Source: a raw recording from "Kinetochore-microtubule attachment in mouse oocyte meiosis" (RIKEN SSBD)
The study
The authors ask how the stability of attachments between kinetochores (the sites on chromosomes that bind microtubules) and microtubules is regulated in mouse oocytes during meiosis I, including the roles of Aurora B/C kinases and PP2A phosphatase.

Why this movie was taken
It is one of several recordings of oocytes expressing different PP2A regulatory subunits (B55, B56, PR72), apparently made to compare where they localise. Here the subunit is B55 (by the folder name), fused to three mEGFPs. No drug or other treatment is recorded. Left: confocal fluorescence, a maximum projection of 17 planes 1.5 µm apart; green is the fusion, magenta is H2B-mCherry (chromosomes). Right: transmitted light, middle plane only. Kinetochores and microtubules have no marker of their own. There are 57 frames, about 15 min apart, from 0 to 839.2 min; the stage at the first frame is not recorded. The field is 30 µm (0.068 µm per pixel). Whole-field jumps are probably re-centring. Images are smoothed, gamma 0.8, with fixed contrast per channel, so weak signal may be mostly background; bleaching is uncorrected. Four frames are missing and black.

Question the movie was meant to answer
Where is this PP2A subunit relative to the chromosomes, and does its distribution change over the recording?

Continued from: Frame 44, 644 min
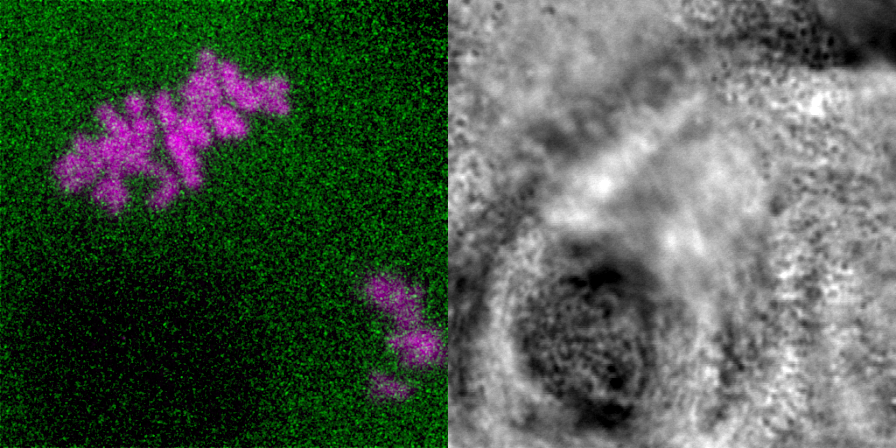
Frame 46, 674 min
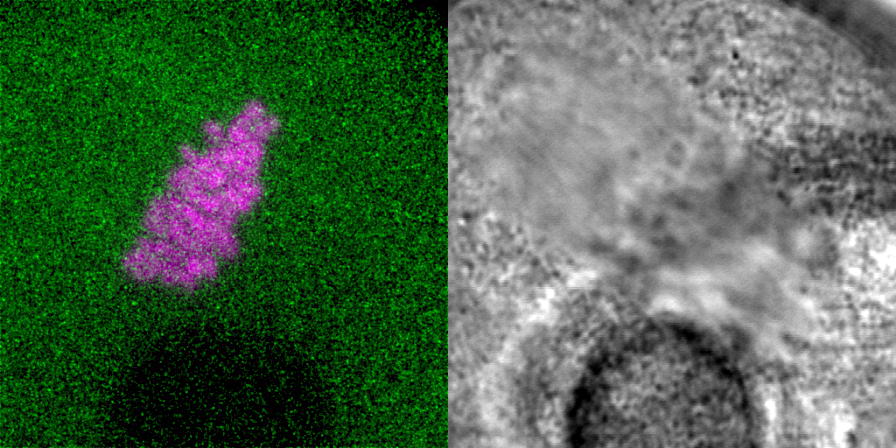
The oocyte's chromosomes have congressed into a compact plate, so meiosis II has probably reached or is close to metaphase, about 3 h after homologues separated. The ragged band turns by roughly 35 degrees and narrows by 659 min, leaving one round chromosome several micrometres to the side. By 674 min no separate outlier remains and the plate is about 14 µm by 5–6 µm, so that chromosome probably joined it. Sister kinetochores are presumably attached to opposite poles, though neither kinetochores nor microtubules are labelled, and a more edge-on view could add to the narrowing.

The organelle-poor zone now extends lengthwise across the plate, as expected for a bipolar spindle. In mouse oocytes, cytostatic factor normally holds this state by restraining APC/C. The second chromosome set has left the field, probably because of re-centring.

B55 is not enriched along the plate and forms no foci there. Its slightly brighter signal away from the excluding body is still a broad gradient, so alignment again proceeds without visible recruitment.

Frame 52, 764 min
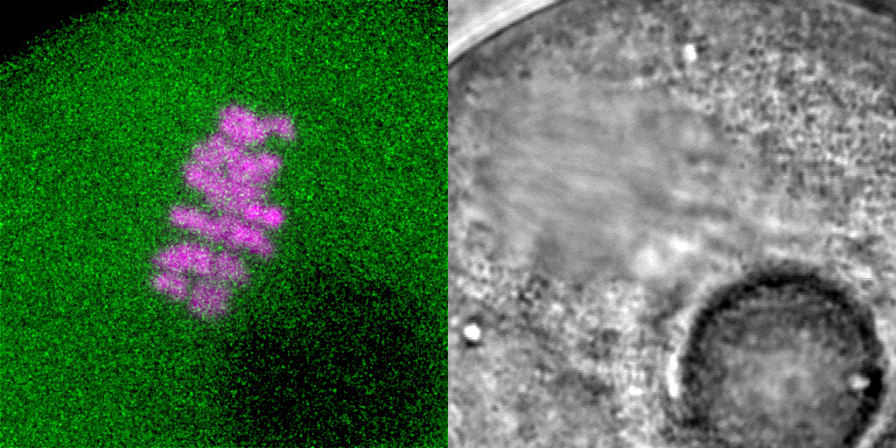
The oocyte is probably holding at metaphase II: over 90 min its chromosomes stay in one plate about 14–16 µm long, and sister chromatids do not separate into two sets. This persistence supports the 674 min reading and fits cytostatic factor restraining APC/C, although the arrest itself cannot be seen.

The plate is not static. It loosens by 689–704 min, showing individual chromosomes, narrows at 719–749 min, then resolves by 764 min into parallel rods lying across it. Small chromosome movements under bipolar pulling could explain this, as could slight changes in viewing angle. Transmitted-light streaks now run parallel to the rods, strengthening this as the spindle axis. The plate has turned by only about 10 degrees, and the excluding body and oocyte edge shift too, so the whole oocyte may have rotated slightly.

B55 remains soluble, without plate enrichment or foci. Its modest brightening is general and larger than any change in H2B; optics or continued synthesis of the fusion could cause it. Sustained alignment still occurs without visible recruitment.

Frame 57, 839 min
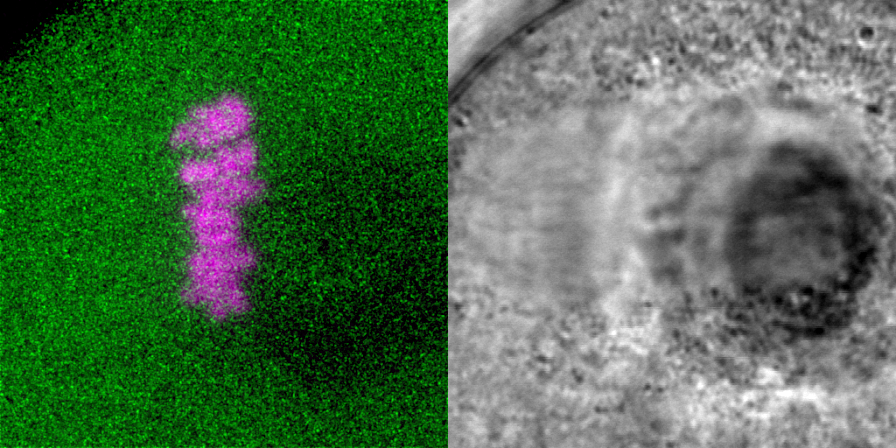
The oocyte remains in a metaphase II-like state to the end, with chromosomes still able to leave and rejoin the plate. At 794 min one lies about 4–5 µm out, toward the excluding body; by 809 min none is separate, so it probably returned within 15 min. An attachment that was lost or unbalanced and then corrected could explain this, but it is a guess: in other mouse eggs, attachments formed by the end of prometaphase II are stable through metaphase II, including wrong ones (PMC6680117). The excursion does support real movement as part of the earlier plate loosening. The final plate is about 15 µm long and 5 µm wide, with no sister separation, which fits continued cytostatic arrest. Its swing past upright and partial return, while the excluding body shifts and blurs, probably reflects the oocyte rolling.

B55 forms no foci on the outlier or plate. From nuclear exclusion through envelope breakdown, both alignments and homologue separation, it behaves as a soluble cytoplasmic protein. It was raised throughout the organelle-poor zone during early meiosis I, but it never concentrated on the chromosomes. Weak kinetochore binding, or regulation of its activity without relocation, remains possible.

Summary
This oocyte completed meiosis I and reached a metaphase II-like state. At 0 min its nucleus was intact and excluded B55. The envelope broke down between 15 and 30 min, probably through Cdk1 activation, and the chromosomes condensed into about 20 bivalents. Prometaphase I lasted about 7 h. Bivalents became stretched along a common axis from about 255–300 min, as expected when homologues are pulled toward opposite poles, but the group repeatedly gathered, loosened and turned before the last outlier joined at 450–465 min. Homologues had separated by 480 min, consistent with separase cutting arm cohesin. One set stayed condensed in the oocyte without a nucleus re-forming; the other, in view by 569–599 min, probably entered a polar body, although extrusion was never clearly seen. The oocyte's chromosomes formed a plate by 674 min and largely kept it to 839 min, fitting cytostatic arrest. The spindle's microtubules and attachments are inferred throughout.

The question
The movie answers this clearly for bulk B55, but only partly for kinetochores. B55 is cytoplasmic and kept out of the nucleus (0 min), then enters at envelope breakdown. At 30 min it is about 1.5 times brighter in the former nucleus than in distant cytoplasm, and a weaker excess, up to about a third, fills the organelle-poor zone around the bivalents until at least 270 min. Later dimness there mostly follows the shadow of the dark excluding body. B55 shows no sustained enrichment on the chromosomes and no foci on bivalents (90–300 min) or the later plate (674–839 min). Loss of nuclear exclusion is the main change. Kinetochores are unmarked, and between about 375 and 555 min, including anaphase, the signal is too weak to reveal even fairly strong foci. Other B55 oocytes in the set also show no chromosome enrichment, but their spindle zone ranges from slightly brighter to clearly dimmer than the cytoplasm. In the one B56 oocyte compared, that subunit concentrates strongly in the spindle zone. A published immunofluorescence study likewise found B55α spread through the oocyte after envelope breakdown, but mainly nuclear before it (PMC5432312), unlike this fusion. Phosphatase activity was not measured.

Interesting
1. Bivalents stretch before they align, and some far from the equator are stretched too (375–405 min). Bipolar pulling may precede stable positioning. I am fairly confident of the stretching, less so of its cause, because spindle tilt affects the view. Tracking in 3D with labelled kinetochores and microtubules, plus cold treatment to reveal stable attachments, would test this.

2. B55 is brighter in the former nuclear region at 30 min and stays modestly raised in the organelle-poor zone for hours. Organelle exclusion could explain this, as for inert GFP in worm oocytes (PMC11222656), or B55 may bind spindle material weakly. The excess is fairly certain in this oocyte, but it varies among the others. Co-expressing an inert fluorescent protein of similar size, imaging every minute and measuring B55 mobility by photobleaching would separate these.

3. A chromosome lies outside the metaphase II plate at 794 min, but none does at 809 min. Attachments may still be lost and corrected during arrest, although other work finds them stable then (PMC6680117). Its return is probable, although overlap could hide it. Faster 3D imaging with marked kinetochores, with and without Aurora B/C inhibition, would test whether this is error correction.

